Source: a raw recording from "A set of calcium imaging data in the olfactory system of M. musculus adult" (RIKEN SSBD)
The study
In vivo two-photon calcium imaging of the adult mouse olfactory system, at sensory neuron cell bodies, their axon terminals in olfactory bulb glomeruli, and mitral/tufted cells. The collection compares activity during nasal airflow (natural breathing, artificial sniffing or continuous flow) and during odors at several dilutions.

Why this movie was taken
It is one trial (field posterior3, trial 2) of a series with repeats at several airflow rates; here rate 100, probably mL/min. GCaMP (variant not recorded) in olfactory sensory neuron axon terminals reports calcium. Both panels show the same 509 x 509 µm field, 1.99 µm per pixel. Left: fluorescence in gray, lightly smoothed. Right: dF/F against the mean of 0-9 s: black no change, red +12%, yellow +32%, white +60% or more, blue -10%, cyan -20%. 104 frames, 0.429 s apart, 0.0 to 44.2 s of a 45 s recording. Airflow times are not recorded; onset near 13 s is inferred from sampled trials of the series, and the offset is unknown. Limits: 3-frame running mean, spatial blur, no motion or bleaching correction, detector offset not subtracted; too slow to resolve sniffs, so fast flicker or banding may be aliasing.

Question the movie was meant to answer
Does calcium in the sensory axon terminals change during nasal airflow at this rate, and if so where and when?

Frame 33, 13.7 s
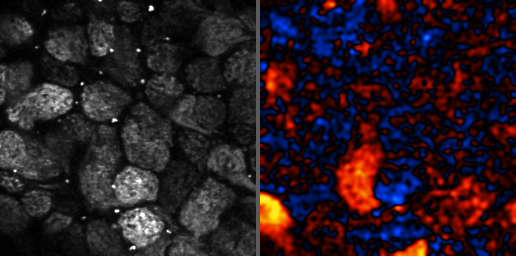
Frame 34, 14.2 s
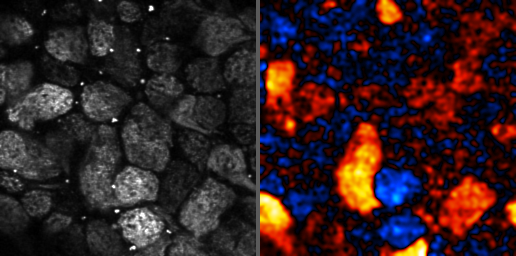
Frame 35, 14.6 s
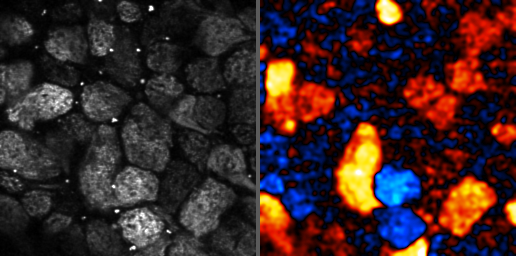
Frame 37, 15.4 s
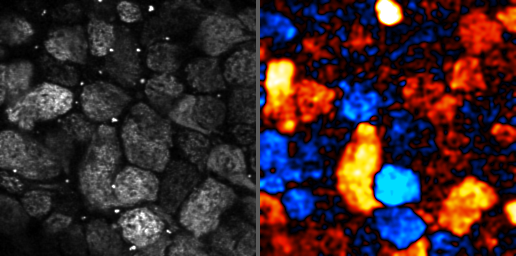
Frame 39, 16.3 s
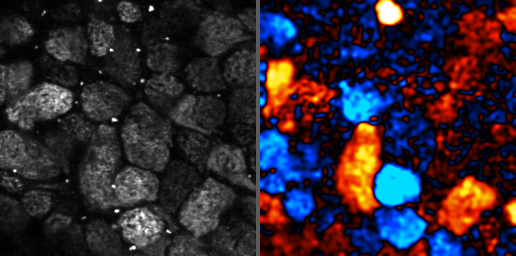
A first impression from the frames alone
Three-phase response: fast onset peak, decay during flow, then a long-lasting rise after the turn. Seen: these terminals lead the response, peak near 33% at 14.2 s, fall to about 2% by 24.5 s, then rise from the common turn to about 14% by 29 s and still hold near 13% at 44.2 s. Slow clearance cannot explain a rise from near baseline. Inference: excitation and a slower suppression probably coexist in this receptor channel, and removing airflow unmasks calcium entry that stays above the starting level for at least 15 s. The background predicts no offset response.

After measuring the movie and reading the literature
One smell-nerve cluster brightens again after airflow stops
One cluster of mouse smell-nerve endings brightens when air starts moving through the nose, settles, dips when the air apparently stops, then brightens again and stays above its starting level for about 20 seconds, in four of four recordings at one flow rate; no other cluster of the 23 measured does this.

The cause of this response cannot be settled here: valve times, varied flow durations, odour-free controls and cell-body recordings are missing, and all movies come from one field, probably one mouse.

What is seen is firm. A dim glomerulus at the lower-left edge, a cluster of axon endings that in mouse normally share one odorant receptor (established knowledge), peaks at +34% at 14.2 s, ahead of the five other activated glomeruli measured. It settles near +9%, dips to +2.5% at 24.45 s, presumably when flow stops, climbs to +15% by 28-31 s and is still +12% at 41-44 s. All four rate-100 trials show it. Segmenting the field gave 12 excited and 11 suppressed regions; only this one shows a clear dip and late rise. Baseline pseudo-events reach 0.007 against rises of 0.094-0.133, and tissue shift is too small. Averaging and blur cannot make such a rise. One caution: bright reference pixels dim by 11-16% during flow, so a slight axial shift is not excluded, though it has recovered by the late phase.

Other rates differ. At 50 (one trial) the endings rise again to about +19% during flow and then fall, with no late rise. At 200 (one trial) a brief onset is followed by suppression beyond the -20% display limit and slow recovery. The late +9% at 200 is not specific, because the whole field drifts up by 4% there.

Interpretation. A positive component lasting tens of seconds is needed in four of four trials. Starting it at flow stop fits slightly better in four of four than starting it at flow onset behind suppression, but with assumed shapes the margin is thin. The offset version needs little suppression at rate 100, so the claim that excitation and suppression coexist rests mainly on the single rate-200 trial. Against a general rebound, the two strongest suppressed glomeruli return to about zero at rate 100, and a small suppressed neighbour overshoots 3% in only two of four trials. Early and late maps match (r 0.84), so both phases come from the same endings. Odour or humidity in the air line and presynaptic inhibition remain possible.

The probable source, Iwata and colleagues 2017, is known here only from citations; its Fig. 1D may display this series. The nearest paper opened, PMC7378796, concerns sniff-locked terminal signals, and the passages read describe no rise after flow stops. Key papers were closed, so novelty is provisional. The observation stands; the unmasking and calcium-entry mechanism is unproven.

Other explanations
(a) Masked aftereffect begun during flow, about 40%. For: large central and right-hand glomeruli keep +17% and +14% about 20 s after flow at rate 200 without a dip-and-rise. Against: slightly worse fit in 4 of 4 trials.

(b) Offset-triggered or post-suppression rebound in the receptor cell, or release from presynaptic inhibition, about 40%. For: better fit in 4 of 4 trials; at rate 50 a small neighbour suppressed by flow overshoots to +7.6%. Against: that neighbour exceeds +3% in only 2 of 4 rate-100 trials (+4.9, +3.8, +1.3, -0.6%); the two strongest suppressed glomeruli stay negative (-6 to -13%) at 28-31 s and end within 2.3% of zero at rate 100; 0 of 11 suppressed regions rebound strongly.

(c) Odour, humidity, temperature or mucus change carried by the air, about 15% as main cause. It could also underlie (a) or (b). Not testable here.

(d) Motion, focus, drift, bleaching or display, under 5%. Against: 4 of 4 repeats in one region, field mean -0.2% late at rate 100. For: the bright-pixel dimming during flow noted above.

(e) Fixed-time drift: rates 50 and 200 follow other courses after 24 s, but flow times appear the same throughout, so locking to flow stop is inferred.

(f) Slow indicator clearance alone: cannot produce a rise.

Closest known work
Nearest opened: PMC7378796 (passages): mouse sensory terminals lock to sniffs, citing Iwata 2017 for mechanosensation. Same: terminal calcium and nasal airflow. Differs: sniff-cycle timing; no rise after flow stops in passages read. Left as new: the dip and lasting late rise in one glomerulus at rate 100, and its different response at 50 and 200.

PMC12506969 (passages): airflow responses of bulb inhibitory neurons grow with flow and return to baseline. Differs: cell type, 2 s stimuli.

PMC3027679 (passages): rat, imposed nasal flow rates. Differs: mitral/tufted spikes and field potentials.

PMC7335155 (passages): inhibitory odour responses seen in sensory terminals; presynaptic GABAB/D2 inhibition discussed. Differs: odours, no offset rise in passages read.

PMC7073388, PMC9352350 (passages): terminal odour responses; no offset rise in passages read.

PMC4826873, PMC5676773 (opened, no match for rebound): receptor neuron inhibition.

Not open: PMC6596515 (airflow patterns in the bulb), PMC4299258 (receptor mechanosensitivity), checks.

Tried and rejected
Raw-data handling: the 3-frame mean smears edges by about 0.4 s and the blur mixes about 4 um; neither can create a 10-point rise over 4 s. Clipping at -20% hides the depth of the rate-200 trough only. The baseline is 0-9 s; the level just before flow was -1% in the main movie and -3% at rate 50, small against the late level at rate 100.

Motion: a check. Neuropil spill: checks. Overlapping second glomerulus: a check. Carry-over between trials: baseline gray 0.048, 0.043, 0.049, 0.048, no build-up.

Results against my reading: the late +8.9% at rate 200 is not specific, since the field mean ends at +4.3% and 121 of 215 suppressed blocks end above +3%, so I do not count it as a rebound. An early fit had unbounded, degenerate amplitudes in the model without a late component; the bounded per-trial refit replaces it. In a check this glomerulus's steepest fall (23.2-24.0 s) tends to precede that of other glomeruli (21.9-25.7 s, mostly 24.4-24.9 s), which I cannot explain without valve times. My first draft said the small neighbour overshoots in three rate-100 trials; it is two of four above +3%.

